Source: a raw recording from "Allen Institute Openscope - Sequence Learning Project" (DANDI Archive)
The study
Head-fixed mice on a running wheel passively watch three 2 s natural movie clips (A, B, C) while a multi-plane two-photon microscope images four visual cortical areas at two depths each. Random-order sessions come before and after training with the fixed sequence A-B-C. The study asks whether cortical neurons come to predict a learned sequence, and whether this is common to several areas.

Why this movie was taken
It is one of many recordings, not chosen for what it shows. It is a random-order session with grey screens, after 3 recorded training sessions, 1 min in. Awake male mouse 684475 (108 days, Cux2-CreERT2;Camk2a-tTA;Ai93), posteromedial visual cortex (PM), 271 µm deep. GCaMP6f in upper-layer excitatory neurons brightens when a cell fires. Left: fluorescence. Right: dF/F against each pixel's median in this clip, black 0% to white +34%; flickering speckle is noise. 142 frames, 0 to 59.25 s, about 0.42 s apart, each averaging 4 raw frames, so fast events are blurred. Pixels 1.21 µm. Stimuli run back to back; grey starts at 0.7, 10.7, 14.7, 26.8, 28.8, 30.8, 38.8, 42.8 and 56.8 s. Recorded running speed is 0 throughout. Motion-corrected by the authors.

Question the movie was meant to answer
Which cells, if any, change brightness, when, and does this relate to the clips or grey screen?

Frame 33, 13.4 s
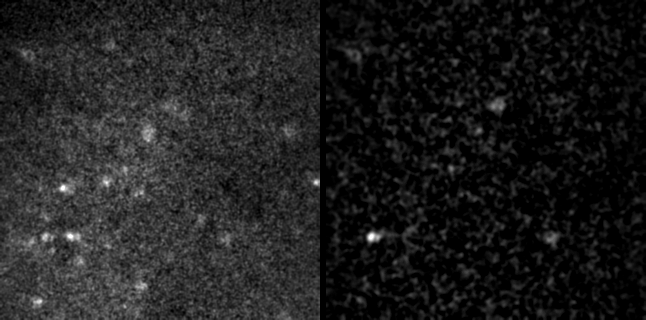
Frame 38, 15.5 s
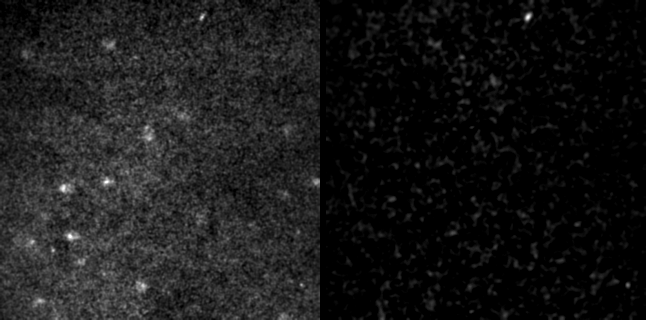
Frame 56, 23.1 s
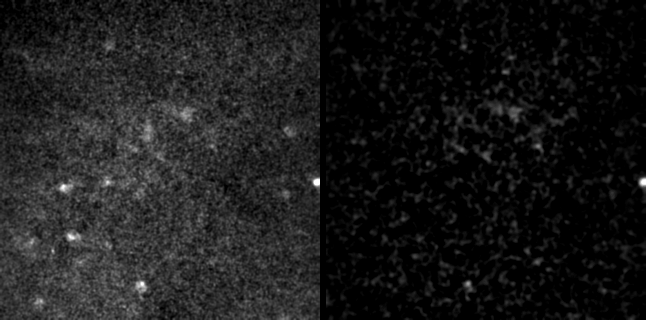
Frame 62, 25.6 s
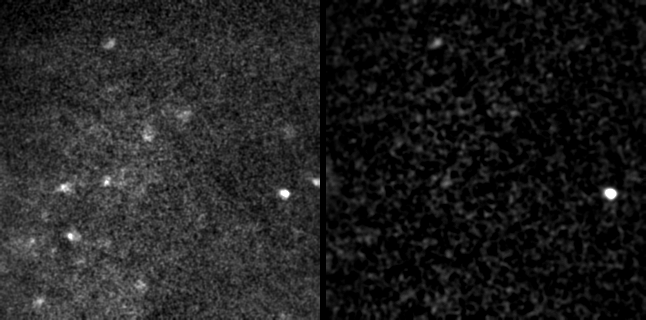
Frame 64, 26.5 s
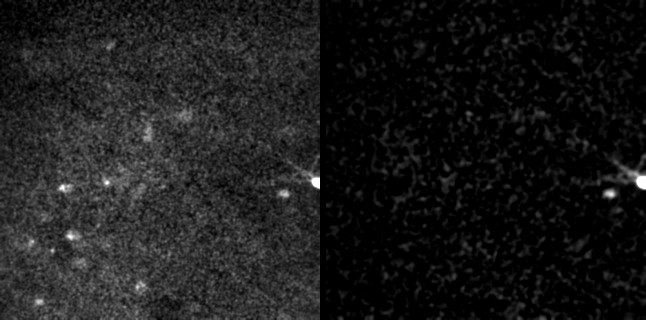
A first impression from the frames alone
A second tiny punctum lights with the grey-only upper-edge structure. Seen: in the 11.8 s and 29.4 s frames, when the upper-edge structure is bright, a much smaller spot appears at one repeated position to its left, in both the fluorescence and dF/F views. It is not evident in the other frames shown, including 15.5 s, when the upper-edge structure is also bright. My notes did not describe it. Inference: two separated, sub-soma-sized spots active together suggest two crossings of one neurite (dendrite or axon) through the plane, or two neurites with common drive. The grey-preferring signal would then come from a cell body outside the plane. It is only a few pixels wide and was seen twice.

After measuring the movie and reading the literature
Two distant neurite spots flash together during grey
In a resting mouse's visual cortex, two spots too small to be cell bodies and about 97 µm apart lit up together in four events within one minute, all four during grey screen, and probably belong to one neuron whose cell body is not in view, though that link is inferred and not seen.

First, what could not be tested: the parent cell body was never seen, no connecting process was found, and neither the full session nor the paired plane was available. That the two spots belong to one neuron is an inference.

What is seen is solid. A punctum at (135,58) brightens with the elongated upper-edge structure at (203,15), 97 µm away, in 4 of that structure's 5 events, and never above 3 noise SD alone. In the fifth, weak event it is within noise. It is the best-correlated remote point in the field (0.73; next 0.48) and the only one of 550 remote pairs above 0.6, and ranks first even without the two events the first reader cited. The reader's statement that it is missing at 15.5 s is wrong: it is present but dimmer. Outside the events the correlation is weak (0.14), so everything rests on four events, the last of them faint.

Movement, saturation and fixed-offset ghosts do not explain it. Local smoothing and a per-pixel median cannot couple distant places, but averaging four raw frames means "together" is only within about 0.42 s.

Next day the same two places peak in one shared frame, at the end of a grey period. Elsewhere, 8 of 1,749 equally spaced window pairs shared a best frame and none was as bright. It is a single event in 1 of 5 greys, and the windows are uncorrelated otherwise (0.01). The training movie, with no grey, shows no paired event.

One neuron crossing the plane twice is the best reading (about 70%): sub-soma sizes, no solo events, and a correlation matching a scaled copy plus noise. An apparent change in brightness ratio between events did not survive a fit with noise in both spots (chi2 6.2, or 3.1 with signal-dependent noise, on 4 df). Two neurons with shared drive (about 20%) gain some weight because two further sources among 34 are as grey-linked as this pair. Paired-plane bleed-through (about 7%) is untested.

All 4 joint events fall in grey, yet only 4 of 9 greys contain one. Stimulus shuffling gives p near 0.001, optimistic since the pair was chosen for looking grey-only. Learning is untested.

The nearest paper opened, PMC12121936, already describes distant ROIs belonging to one neuron and groups them by correlation; PMC6974354 shows sibling dendrites coactive at 0.92. Only this particular pair is new. No source paper was found.

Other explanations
1. Two neurons with common grey or arousal drive: about 0.20. For: 4 of 34 sources (the pair plus (41,185) and (301,285)) reach the lowest possible grey p of 0.007, so grey-linked activity is not unique to this pair; r outside events is low. Against: the other grey-linked site mapped, (302,284), correlates at only 0.48 and differs in event timing; no other remote pair exceeds 0.6.
2. Optical or multi-plane crosstalk: about 0.07. A fixed-offset ghost within this plane is excluded: 0 of 20 other testable sources show one. Bleed-through from the paired plane cannot be tested here, and would move the source to another depth rather than split one signal in two.
3. Motion, z-shift, noise or display artefact: about 0.03. Against: sub-pixel shifts, several events, exclusivity and next-day coincidence. Z-motion was judged only from brightness and shift.
Grey preference: 4 of 4 joint events are in grey, but only 4 of 9 greys contain one. p = 0.007 by circular shift (the floor for 142 shifts), 0.0006 and 0.0012 by shuffling stimulus labels. The pair was picked because it looked grey-only, so these p values are optimistic, and the two traces are not independent.

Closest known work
Nearest, PMC12121936 (opened by keyword): single axons and dendritic branches go in and out of the field, so one neuron appears as disconnected, far-apart ROIs, grouped by activity correlation. Same: phenomenon and logic. Differs: hippocampal CA3 axons, many ROIs. Left as new: only this particular pair in PM, with grey-period events.
PMC6974354 (opened by keyword): sibling tuft branches of single V1 layer 5 neurons correlate at 0.92; in one example a different neuron's branch at 0.13; branch-specific events below 3%. Same: coactive separate segments of one neuron. Differs: sparse labelling, reconstructed cells.
PMC10192216 (opened by keyword): same mouse line and OpenScope programme; spatially discontinuous dendritic segments allowed in one ROI; L2/3 dendrite pairs with r > 0.8 about 0.01%; the Fig. 9 caption indicates stimulus-offset transients to grey. Differs: Gabor and flow stimuli, distal dendrite planes. By its 0.8 merging rule our pair (0.72-0.76 before noise correction) would not be merged.
PMC5792425, PMC6664352 (abstracts only): correlated bouton activity in visual cortex; review of compartment signals.

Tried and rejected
Straight connecting neurite: none. More segments of the same neuron: next sites (302,284) and (198,222) have independent or lagging events. Motion, global brightness, saturation. Fixed-offset ghost. Event-dependent ratio: a check suggested it; the better fit in a check does not support it, so it was dropped. Grey preference unique to the pair: rejected, 4 of 34 sources show it equally. Similar small remote pairs elsewhere: 0 in the other 5 movies. Training movie: no pair. Literature on suppressed-by-contrast or grey-active cells and mesoscope crosstalk: nothing closer.

